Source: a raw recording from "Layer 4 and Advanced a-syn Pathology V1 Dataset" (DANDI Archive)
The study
Mice received alpha-synuclein preformed fibrils, which seed Lewy-like aggregates, in primary visual cortex (V1), and neuronal calcium was imaged there in vivo months later, in layer 4 (another mouse line) and at an advanced stage (Thy1-jRGECO1a mice).

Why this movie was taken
It is one of many recordings, collected to follow V1 activity at the advanced stage; it was not chosen for what it shows and may be uneventful. Live Thy1-jRGECO1a mouse 1169, 11 months after injection; the file does not say whether it got fibrils or was a control. Two-photon imaging of jRGECO1a, a red calcium indicator in excitatory neurons that brightens when they fire; it does not label aggregates. The run is labelled DG, read as drifting gratings; stimulus times are not stored. Left: fluorescence, fixed contrast. Right: same field, rise above each pixel's 30th percentile in the clip (dF/F), black 0% to white +39%; fine speckle is noise, embossed edges are tissue motion. The clip is a 59.6 s excerpt, 150 frames, 0.4 s apart (10 Hz, four raw frames averaged), rigidly aligned and smoothed in time and space, so brief events are blurred. Bleaching is not corrected. Scale not recorded; the picture may be rotated or mirrored.

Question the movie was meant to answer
Which cells or areas in this V1 field, if any, change in calcium signal during the run, when, and are changes isolated or shared?

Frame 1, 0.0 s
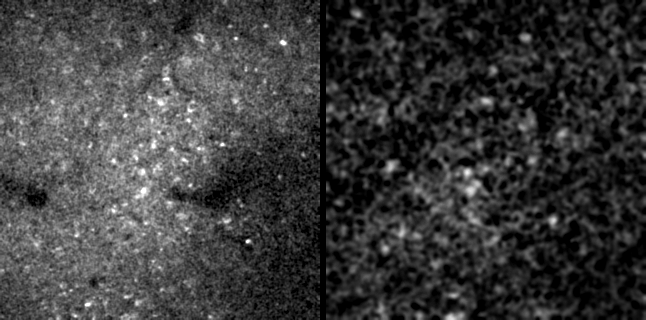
The tissue is the primary visual cortex of a living mouse, a mesh of excitatory neurons whose dendrites and axons carry jRGECO1a. When a neuron fires, voltage-gated channels admit calcium, the indicator binds it and brightens, then fades over some hundreds of milliseconds as calcium is pumped out. In healthy V1, drifting gratings drive neurons tuned to their orientation and direction, while arousal and locomotion shift many cells together. The recording asks whether responses here are isolated or shared; alpha-synuclein aggregates could disturb such activity, but this animal's treatment is unknown.

Diffuse neuropil fills most of the field, and unlabelled blood vessels probably make the dark gaps and the shadow beside the centre. The compact bright puncta look too small for most to be whole cell bodies; some may be cell bodies or processes cut in section, others indicator stored in lysosomes, which is known for jRGECO1a, so brightness alone does not mean firing.

At this moment activity appears sparse. A small cluster beside the central vessel shadow is above its baseline and overlaps bright puncta, with a few scattered spots elsewhere, while most neuropil stays near baseline. Without earlier frames, I cannot tell whether these are decaying transients, ongoing activity or noise.

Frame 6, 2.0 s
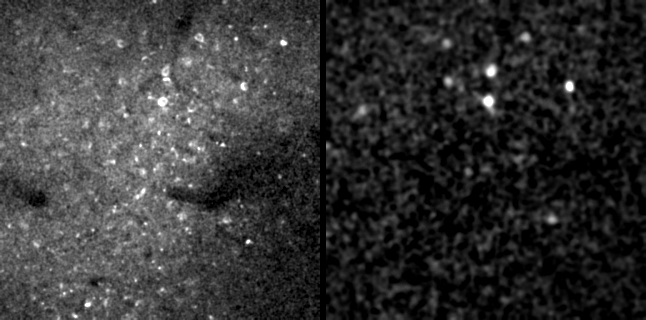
A few neurons now fire almost together while most of the field stays quiet. Two neighbouring cells above the central puncta and a third farther to the side brighten strongly between 1.2 and 1.6 s, the lower neighbour already faintly up at 1.2 s, and all three remain high at 2.0 s. Several weaker spots join them. In the fluorescence, the brightest appear as rings, as expected for cell bodies whose indicator fills the cytoplasm but not the nucleus, so more of these small structures are somata than I first suggested.

Calcium is probably entering during bursts of spikes, and the sustained signal suggests continued firing or slow clearance, though smoothing blurs both. Shared tuning to a grating could recruit this scattered subset, but stimulus timing is unknown. A small focus shift could contribute, yet flat neighbouring neuropil argues for cell-specific activity.

The earlier cluster beside the vessel faded within about a second, consistent with a decaying transient or noise.

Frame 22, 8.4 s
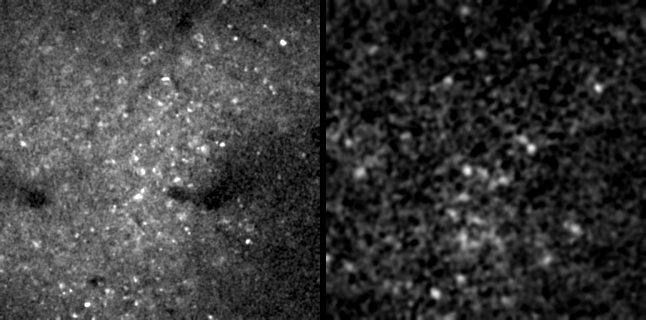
The three neurons that fired together fall back at different rates, two near baseline by 3.2 s and the side cell nearer 4 s, which favours a brief shared burst over slow clearance in all of them. Activity then passes to other cells. A soma near the end of the central vessel is bright at 3.2 s, quiet at 4.8 s, bright again from 6.4 to 7.6 s and fading at 8.4 s, so it probably fired in at least two bouts. A cell at the lower edge is strong from 4.0 to 5.2 s. The ring-shaped cell in the upper field peaks at 5.6 to 6.4 s and is off by 7.2 s, another upper cell is strong from 6.8 to 7.6 s, and a cell below the vessel shadow, also active at 2.0 s, returns at 7.2 s. Differently tuned cells taking turns could explain this, as could spontaneous firing.

Beneath them the neuropil swells weakly to about 5 s, ebbs by 7.2 s and rises again at 8.4 s, first beside and below the vessel. Shared synaptic input fits this return, though the tissue is also sliding slightly sideways at 8.4 s, which could create some of the scattered spots.

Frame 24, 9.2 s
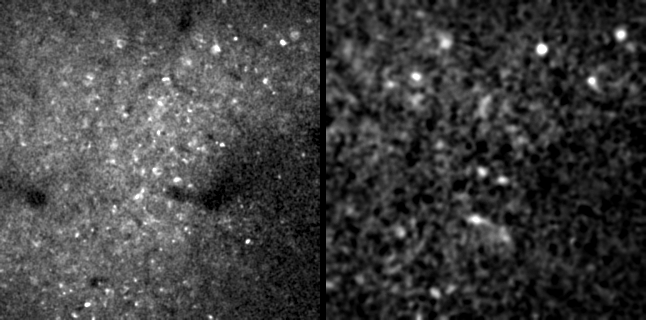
Several neurons in the upper field brighten together as the neuropil reaches its highest level so far, as expected if a shared input has arrived, although a small slide of the tissue blurs which cells truly took part. Two cells toward the upper edge, faintly up at 8.8 s, are strong at 9.2 s, joined by at least three other compact cells. The neuropil peak comes about four seconds after the one near 5 s. Over the same 0.4 s two ring-shaped somata nearby fade from the fluorescence and bright puncta elsewhere dim. Calcium decay can dim a cell, but the tissue has slid slightly sideways since about 7 s, so some cells may be leaving or entering the optical section. Fine dark gaps, taken together, stay at least as dark against the bright neuropil as before, so a large change of depth is unlikely.

Beside the vessel, the soma active at 6.8 s fades while two neighbours are up, and the fluorescence shows a ring at one of them. Below, the diffuse patch narrows to a streak that could be a lit process or a displaced edge, so I cannot separate firing from displacement at that site.

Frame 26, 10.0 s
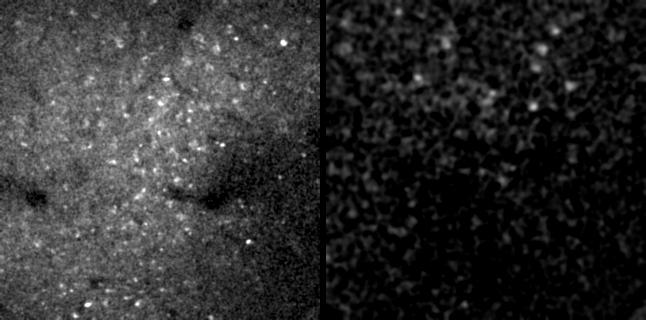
The field's calcium signal drops as a whole, and shared input is probably ebbing, as it did after the rise near 5 s, with some tissue displacement added. The neuropil loses about 5% of its brightness between 9.2 and 10.0 s, and by then most of it, especially around and below the central vessel, lies at or below its baseline. Some puncta also weaken and the tissue slides back sideways over the next second, so part of the exchange of bright somata and gaps comes from movement rather than from calcium.

The cells do not fade in step. The two neurons beside the vessel weaken by 9.6 s, whereas three upper cells are strong at that moment and fall only by 10.0 s; staggered decays like these fit separate bursts being cleared. A few other compact spots in the upper field are weakly up at 10.0 s, and one is the side cell that fired at 2.0 s, so this is probably a second response in that neuron. The streak below the vessel breaks up and disappears, which fits displacement or an ended local input.

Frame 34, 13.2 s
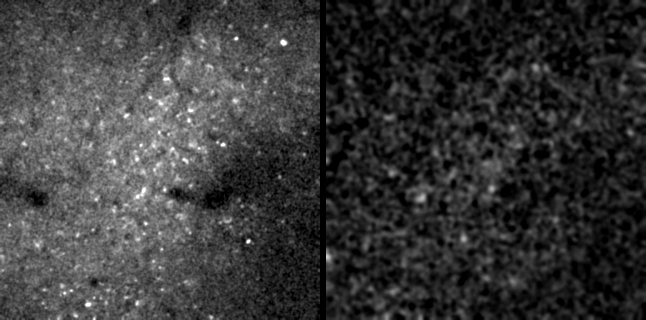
The field first goes quiet, then a few neurons fire, and finally the neuropil rises weakly together for the third time at a four-second spacing. The upper cells left over from 10.0 s fade by 11.2 s, when most of the neuropil sits at or below baseline. Against it, a neuron just above the central vessel shadow climbs from 11.2 s through 11.6 s and peaks at 12.0 s, joined by a touching neighbour, so that the two look like one elongated body; by 12.8 s both have mostly faded. This stepwise rise in quiet surroundings favours calcium entry during spiking. A compact spot near the lower edge stays up from 11.2 to 12.0 s, and several below the vessel join at 12.0 s, so recruitment overlaps but is not simultaneous.

By 12.8 s a diffuse rise spreads over the centre and lower field, persisting at 13.2 s. Neuropil peaks near 5, 9 and 13 s suggest a regular drive such as repeated gratings. Puncta and dark gaps now look as they usually do, so a shared synaptic input explains this rise better than a depth change.

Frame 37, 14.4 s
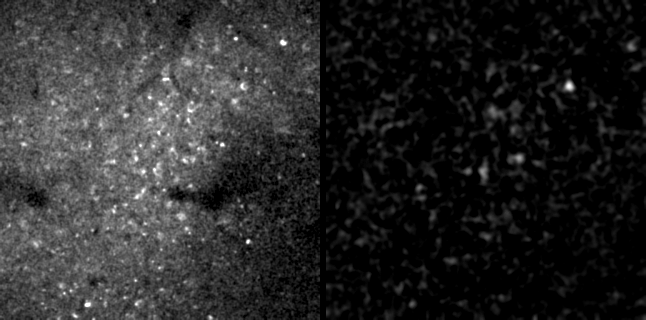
The neuropil's weak shared rise ends on the same schedule as the earlier ones, leaving a few neurons above a mostly quiet field. The diffuse signal persists at 13.6 s, drops by 14.0 s and is largely gone at 14.4 s, so the shared input is probably ebbing. Puncta and vessel gaps keep their usual form, with the gaps no deeper relative to the neuropil, which makes a depth change an unlikely cause.

The cells follow separate time courses. An upper central neuron is up at 13.6 and 14.0 s, then fades by 14.4 s. The crescent-shaped side cell, faint at 13.6 s, is strong at 14.0 and 14.4 s and sits at the site that fired at 2.0 s and again near 10.4 s. It has now responded three times, each time about a second after the neuropil would be expected to peak on its four-second beat, as a visually driven cell would that answers some grating directions and not others. Above the vessel shadow, spots beside the inner end appear at 14.0 s and persist, while the paired spot on the vessel's other side declines. Staggered spiking fits this order.

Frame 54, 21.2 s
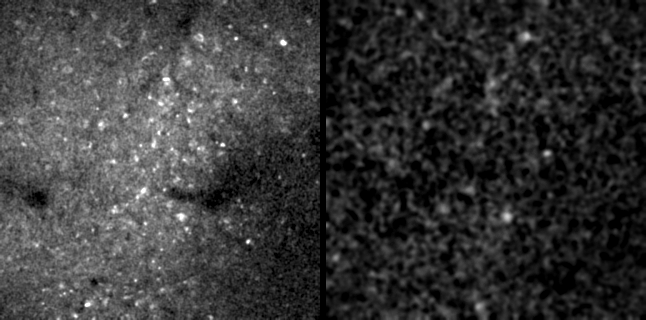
A few neurons keep firing briefly and in turn, while the neuropil falls to a deep trough and then resumes its four-second beat. The side cell active at 14.4 s is off by 15.2 s, when the neuropil is about 9% below its usual level. Non-responsive bright puncta keep their contrast through this drop, which uniform dimming would shrink, so a real pause in neuropil drive is likelier. The vessel shadow dims too, but it lies over labelled tissue, so that does not argue against a neural cause. An upper central cell stands out from 15.6 to 16.0 s, and a cell at the side edge is strong at 16.4 and 16.8 s.

At 17.6 s the ring-shaped soma near the upper edge brightens strongly, probably a burst of spikes; it is back near baseline at 18.8 s and weakly up at 21.2 s. A crescent-shaped cell below the vessel shadow fires strongly around 19.2 s. Two close neighbours above the vessel's end light up together at 18.8 s and are off by 20.0 s. Shared input or tuning could pair them.

A compact spot just below the vessel peaks at 20.8 s as the neuropil rises, first below the vessel and field-wide by 21.2 s. In this mouse's run without visual stimulation, over the same field, no such four-second beat appears.

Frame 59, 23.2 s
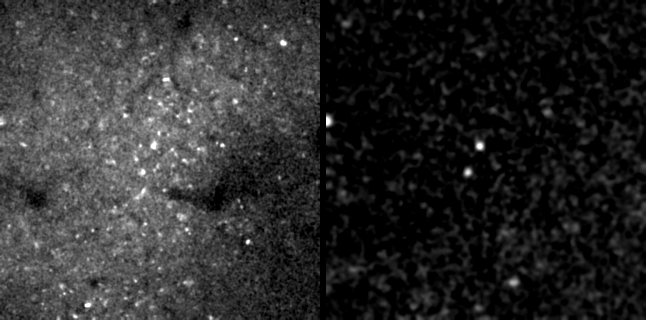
Three sites become active almost together while the neuropil sinks toward its next trough. Two close neighbours above the end of the central vessel light up at 22.8 s, the upper one already raised at 22.4 s, and the side-edge cell that fired at 16.8 s is strong at 22.8 s. All stay high at 23.2 s and brighten in the fluorescence too, so calcium is probably entering during a burst of spikes. The neighbours occupy the same positions as the pair at 18.8 s, so this is the same pair one four-second beat later. Common input or tuning could recruit them together, but the edge cell fired without them at 16.8 s, so the three are not a fixed group.

Earlier, the ring-shaped soma near the upper edge peaks at 21.6 s and is gone by 22.8 s, its second clear bout since 17.6 s.

The neuropil's weak rise peaks at 21.6 s and drains away by 23.2 s. Vessel gaps keep their depth relative to the neuropil and static puncta stay put, so waning shared input explains the fall better than a depth change, and the bright sites are not simply entering focus.

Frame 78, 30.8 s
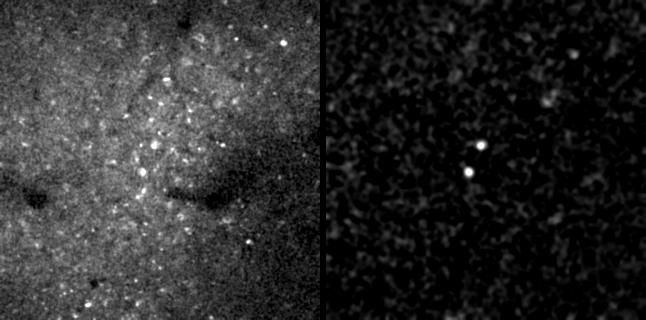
The same two neurons above the end of the central vessel become active together again, as they did near 19 and 23 s, but their partnership is loose. After the 23.2 s burst the upper cell is off by 24.4 s while the lower stays bright; both are near baseline at 25.6 s, then strong together from 30.4 s. The lower cell also had its own bout at 6.4 to 7.6 s with little from the upper one. Overlapping tuning or input could bring them together on some stimulus presentations, and their return as the neuropil reaches a trough favours spiking over focus change.

Between these bouts, other cells take turns. A ring-shaped soma in the upper side field brightens strongly at 24.4 s with weaker neighbours and is off by 25.6 s; the soma just below the vessel's end, also active at 20.8 s, is brightest at 28.0 s and faded at 29.6 s.

At 27.2 s the neuropil drops about 10% below its usual level, exactly when a trough is due on the four-second beat. Static bright puncta keep nearly all their contrast, so neuropil drive probably paused rather than the illumination dimming; what deepened this trough is unknown.

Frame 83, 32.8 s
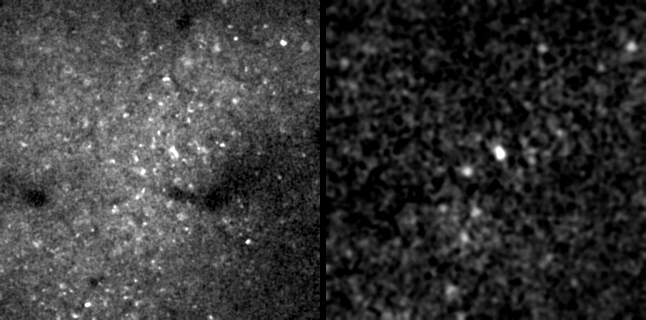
The co-active pair stops firing one cell at a time, and activity passes to neighbours above the vessel shadow. Both cells stay bright at 31.2 s, but the upper is nearly off by 32.0 s while the lower holds near its peak until 32.4 s and is still clearly raised at 32.8 s. The same order followed the 23.2 s burst, so they may share a trigger but differ in spike number or duration; a plateau of two seconds suggests continued firing more than slow clearance.

Two touching spots beyond them, one already up at 31.6 s, peak at 32.0 s and are gone by 32.8 s; they are the sites that brightened together at 12.0 s. An elongated soma between these and the pair appears at 32.0 s, strengthens by 32.4 s and stays high. This staggered order suggests overlapping spiking in a small local group.

From 31.6 s the neuropil also rises weakly, mainly below the vessel, as the next four-second beat begins. Static puncta and gaps keep their form, so shared visual input probably raises it, and the later cells need no focus change to explain them.

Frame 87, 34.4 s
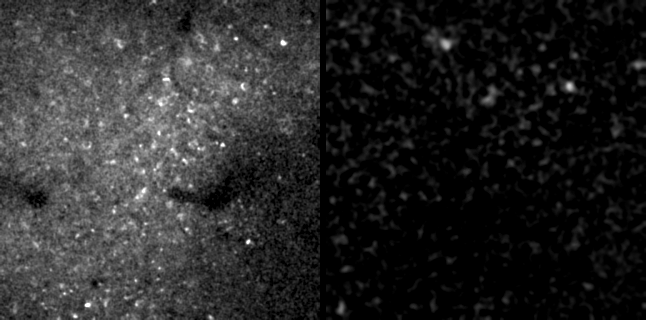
The active cells above the vessel shadow fall silent as the neuropil crests, and activity moves to the upper field. The elongated soma weakens at 33.2 s and is nearly gone by 33.6 s, while the slower member of the pair is near baseline by 33.2 s; calcium clearance after a burst fits both.

Two upper cells appear at 33.6 s, strengthen together at 34.0 s and have weakened by 34.4 s, one clearly outlined as a crescent in the fluorescence. The crescent is the same side cell that fired near 2, 10, 14 and 26 s. Each bout falls at the same point of the four-second beat, about a second after the neuropil's usual peak, and it skips other beats altogether. A visually driven neuron that prefers some gratings would do this, and static puncta around it do not change, so refocusing is a poor explanation. A weaker patch between the two cells persists.

The neuropil's rise spreads across the field at 33.2 and 33.6 s, then falls below baseline in most of the centre and lower field by 34.4 s, sooner there than in the upper field. The lower field also rose first, so the shared input probably reaches the two parts of the field at slightly different times.

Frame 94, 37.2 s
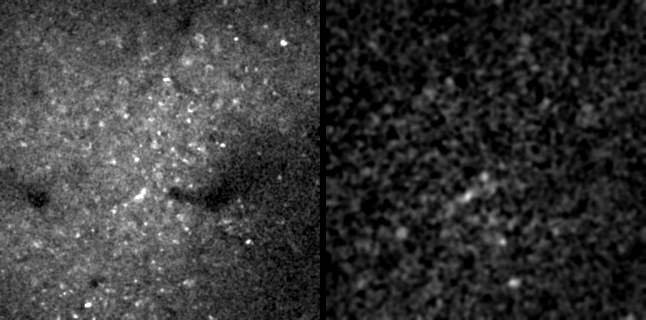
Activity moves from the upper field to a cluster of cells around the end of the central vessel, and then the neuropil rises across the field on its next four-second beat. After a nearly silent trough at 34.8 s, the upper member of the former pair and a cell in the upper field peak at 35.2 s and fade by 36.0 s, consistent with brief spiking. The lower member of the pair stays silent this time, so the two can fire apart.

The bright structure beside the vessel rises from 35.2 s and stays up, along with a spot farther to the side by 36.0 s. A close neighbour and a cell near the lower edge join at 36.4 s, before most of the neuropil rises, so staggered firing is plausible. By 37.2 s the structure looks like a short beaded streak, while puncta and the vessel edge next to it have not moved; calcium in a soma and its process would look like this, although a slight focus change at that spot cannot be excluded.

The neuropil rises first below the vessel, then everywhere by 37.2 s. Fine gaps stay as dark relative to it as before, so shared visual input is the better explanation.

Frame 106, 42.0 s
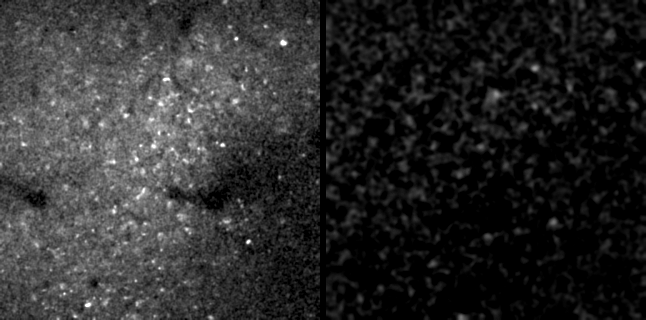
Single neurons keep firing in a staggered order, and the shared signal then sinks to its next trough. The ring-shaped soma near the upper edge brightens strongly at 38.0 s and is off by 38.8 s; it is the cell seen near 17.6 and 21.6 s. The lower member of the former pair, above the end of the vessel, is up at 38.8 s and fading at 39.2 s, when a different soma touching it lights up, peaking at 39.6 to 40.0 s and fading by 40.4 s. So two adjacent neurons fire in succession there. The upper member of the pair then becomes bright at 40.4 s, again without its partner, and stays so at 41.2 s. Meanwhile a crescent-shaped soma just below the vessel shadow stays strong from 39.2 to 41.2 s, and a cell at the lower edge from 40.8 to 41.6 s. These separate time courses favour sustained or repeated spiking.

The neuropil falls by 38.4 s, rises again at 39.6 s, and by 42.0 s lies below baseline around and below the vessel, earlier there than in the upper field. This keeps to the four-second beat, and the static structure does not change with it, so ebbing shared input is likelier than displacement.

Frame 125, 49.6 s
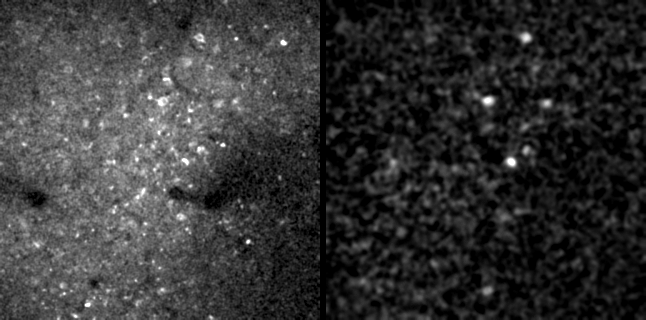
The upper member of the former pair fires in two further bouts, before activity passes to a more scattered group. Its compact body, above the central vessel's inner end, is strong from 44.0 to 45.2 s, weak at 45.6 s, strong again from 47.2 to 48.0 s, fading at 48.4 s and off by 49.6 s, while its lower partner stays silent throughout. Having fired alone repeatedly since 35 s, it clearly does not need that partner. The second peak comes when the rest of the field is near its dimmest, and the cell brightens in the fluorescence too, so renewed calcium entry is likelier than a background change. Between the two bouts the crescent-shaped side cell responds again, peaking at 46.0 s, on its usual point of the four-second beat. Several brief, weaker spots at 43.2 s are gone by 44.4 s.

A neighbour nearer the shadow is bright at 48.8 s and weaker at 49.6 s, when an adjacent soma becomes strong. Three upper cells are also up then: the ring-shaped cell seen at 38.0 s, one of the trio from 2.0 s, and a third. The neuropil rises with them on the next beat, so a shared visual input could have recruited the group.

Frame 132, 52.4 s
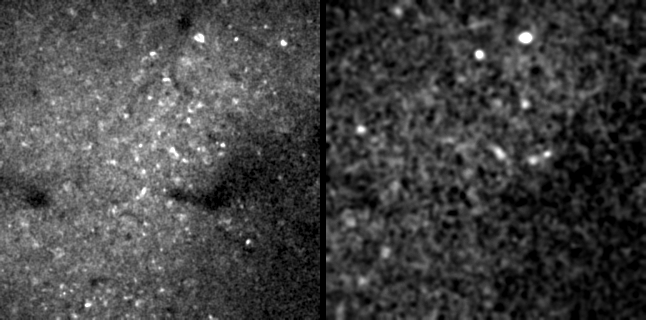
A ring-shaped neuron near the upper edge stays active while its earlier partners fall silent, and a local group above the vessel shadow then returns with the strongest neuropil rise so far. The ring-shaped cell is strong at 50.0 and 50.4 s, dips at 50.8 to 51.2 s, then climbs to its highest level of the interval from 51.6 to 52.4 s, probably two overlapping bouts of spiking. Its outline looks filled rather than ringed by then, as expected when a strong signal spills over the nucleus.

The soma above the vessel shadow fires strongly through 50.4 s and is off by 51.2 s; two upper cells fade sooner, so the group's decay is unequal. Both members of the former pair are briefly and modestly up around 50.4 to 50.8 s. A second cell near the upper edge, the one active near 7 s, appears at 50.8 s and strengthens to 52.0 s.

The neuropil is low at 51.2 s, then rises by 52.4 s. With it the elongated soma and two neighbours above the vessel shadow light up again, at the sites that fired together near 32 s. Their joint return, five four-second beats later, suggests neurons sharing input or tuning, and static structures around them do not change.

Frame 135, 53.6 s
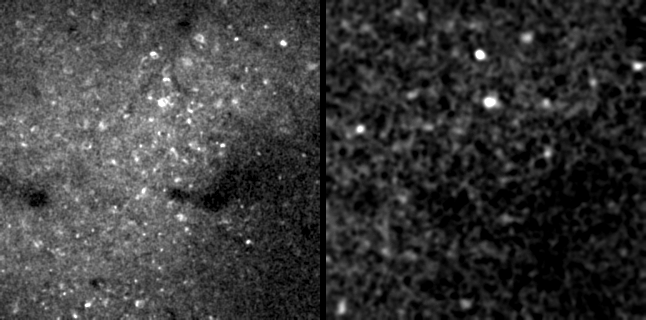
One neuron near the upper edge keeps firing while its ring-shaped neighbour winds down and an upper central soma becomes active again. The ring-shaped cell stays strong at 52.8 s, then falls through 53.2 s and is much weaker by 53.6 s, its filled outline opening back into a ring, consistent with calcium clearing after its bout. The neighbour stays bright through this change, and a cell toward the opposite side keeps pace with it, the two having risen together since about 51 s.

The upper central soma is clear at 53.2 s and strong at 53.6 s, brightening in the fluorescence too. It is the cell that fired at 2.0 s and at 49.6 s, one four-second beat ago, so spiking at a repeated point of the cycle fits better than a cell drifting into focus. A spot at the side edge joins by 53.6 s.

The neuropil's rise drains away by 53.6 s, most clearly around and below the vessel, which also led on earlier beats. The elongated soma above the shadow fades with it. Shared input is probably waning, and the unchanged puncta and gaps give no sign of a shifted plane.

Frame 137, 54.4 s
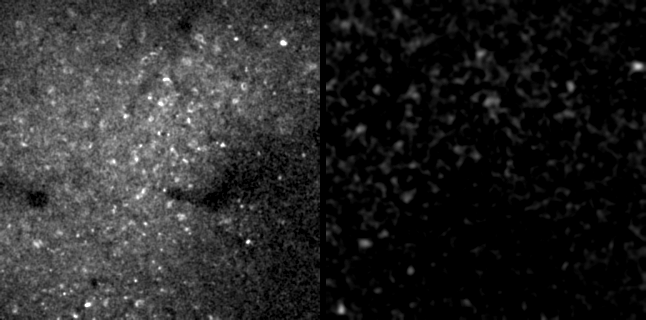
The active neurons fall quiet within about a second as the neuropil sinks, as expected when a shared drive stops and calcium is cleared. The side-edge spot reaches its peak at 54.0 s and is still modestly up at 54.4 s, outlasting the others. The upper central soma and the cell near the upper edge are still bright at 54.0 s but only faintly raised by 54.4 s, as is their companion toward the opposite side. The decline is therefore staggered, and these decays over one frame interval or two fit fast calcium removal.

The neuropil sinks mildly by 54.0 s, then falls to or below baseline almost everywhere by 54.4 s, most completely around and below the vessel, where it also fell first on earlier beats. Static puncta hold their contrast against the dimming neuropil and the vessel gaps keep their shape, so neither a depth shift nor overall dimming explains it well. Ebbing shared input, on the four-second beat, is the simpler reading, and the field may be entering another deep trough like those near 15 and 27 s.

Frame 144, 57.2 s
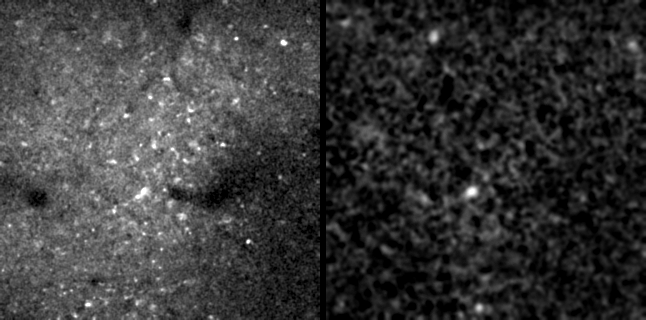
The field first goes almost completely quiet, then activity returns at a few sites before the neuropil rises everywhere on the next beat. At 54.8 and 55.2 s the neuropil is 6% or more below its usual level, with one upper-side spot raised at 55.2 s. Bright puncta that do not respond keep their full contrast, so a pause in neuropil drive is likelier than dimming; it falls exactly where the four-second beat has its trough, as did the deep drops at 15 and 27 s.

By 56.0 s a diffuse cluster beside the vessel's inner end, a spot below its shadow and a strong one at the lower edge are up. The crescent-shaped soma below the shadow, the cell from 39.2 to 41.2 s, peaks at 56.4 s and is off by 57.2 s, as expected for a brief burst. The upper member of the former pair is modestly up from 56.4 s, again without its partner, and a soma near the upper edge appears at 56.8 s.

The bright body beside the vessel peaks at 56.8 s and then weakens as the neuropil rises. Its neighbours stay in place, so calcium in a cell and its process fits. Thin streaks across the lower field show brief tissue motion, perhaps as the animal moves.

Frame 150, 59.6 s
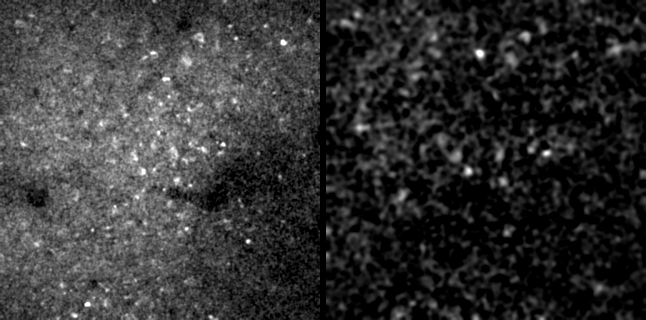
Activity passes to a few separate neurons as the shared neuropil signal wanes from its last crest. The upper-edge soma weakens by 58.0 s, and the bright body beside the vessel fades as a beaded streak. The compact cell just above that body, the lower member of the former pair, rises at 58.0 s, stays strong from 58.4 to 59.2 s and weakens at 59.6 s, this time without its partner. A cell farther from the vessel peaks later, at 58.8 to 59.2 s, and the upper-edge cell active near 52 s returns at 58.4 s and persists. Staggered spiking fits these courses.

The neuropil crests at 57.6 s and falls first around and below the vessel, lingering on the opposite upper side. The lower field has led in this way throughout, by about half a second, so timing of input explains the unevenness better than tilt. The structure matches its average a little less well after 58.4 s, so slight drift may exaggerate the body's disappearance.

Across the clip the neuropil rises about every four seconds, as a repeated grating would drive it, and several neurons fire at fixed points of that beat while skipping some cycles. Direction tuning and effects of pathology cannot be established here.

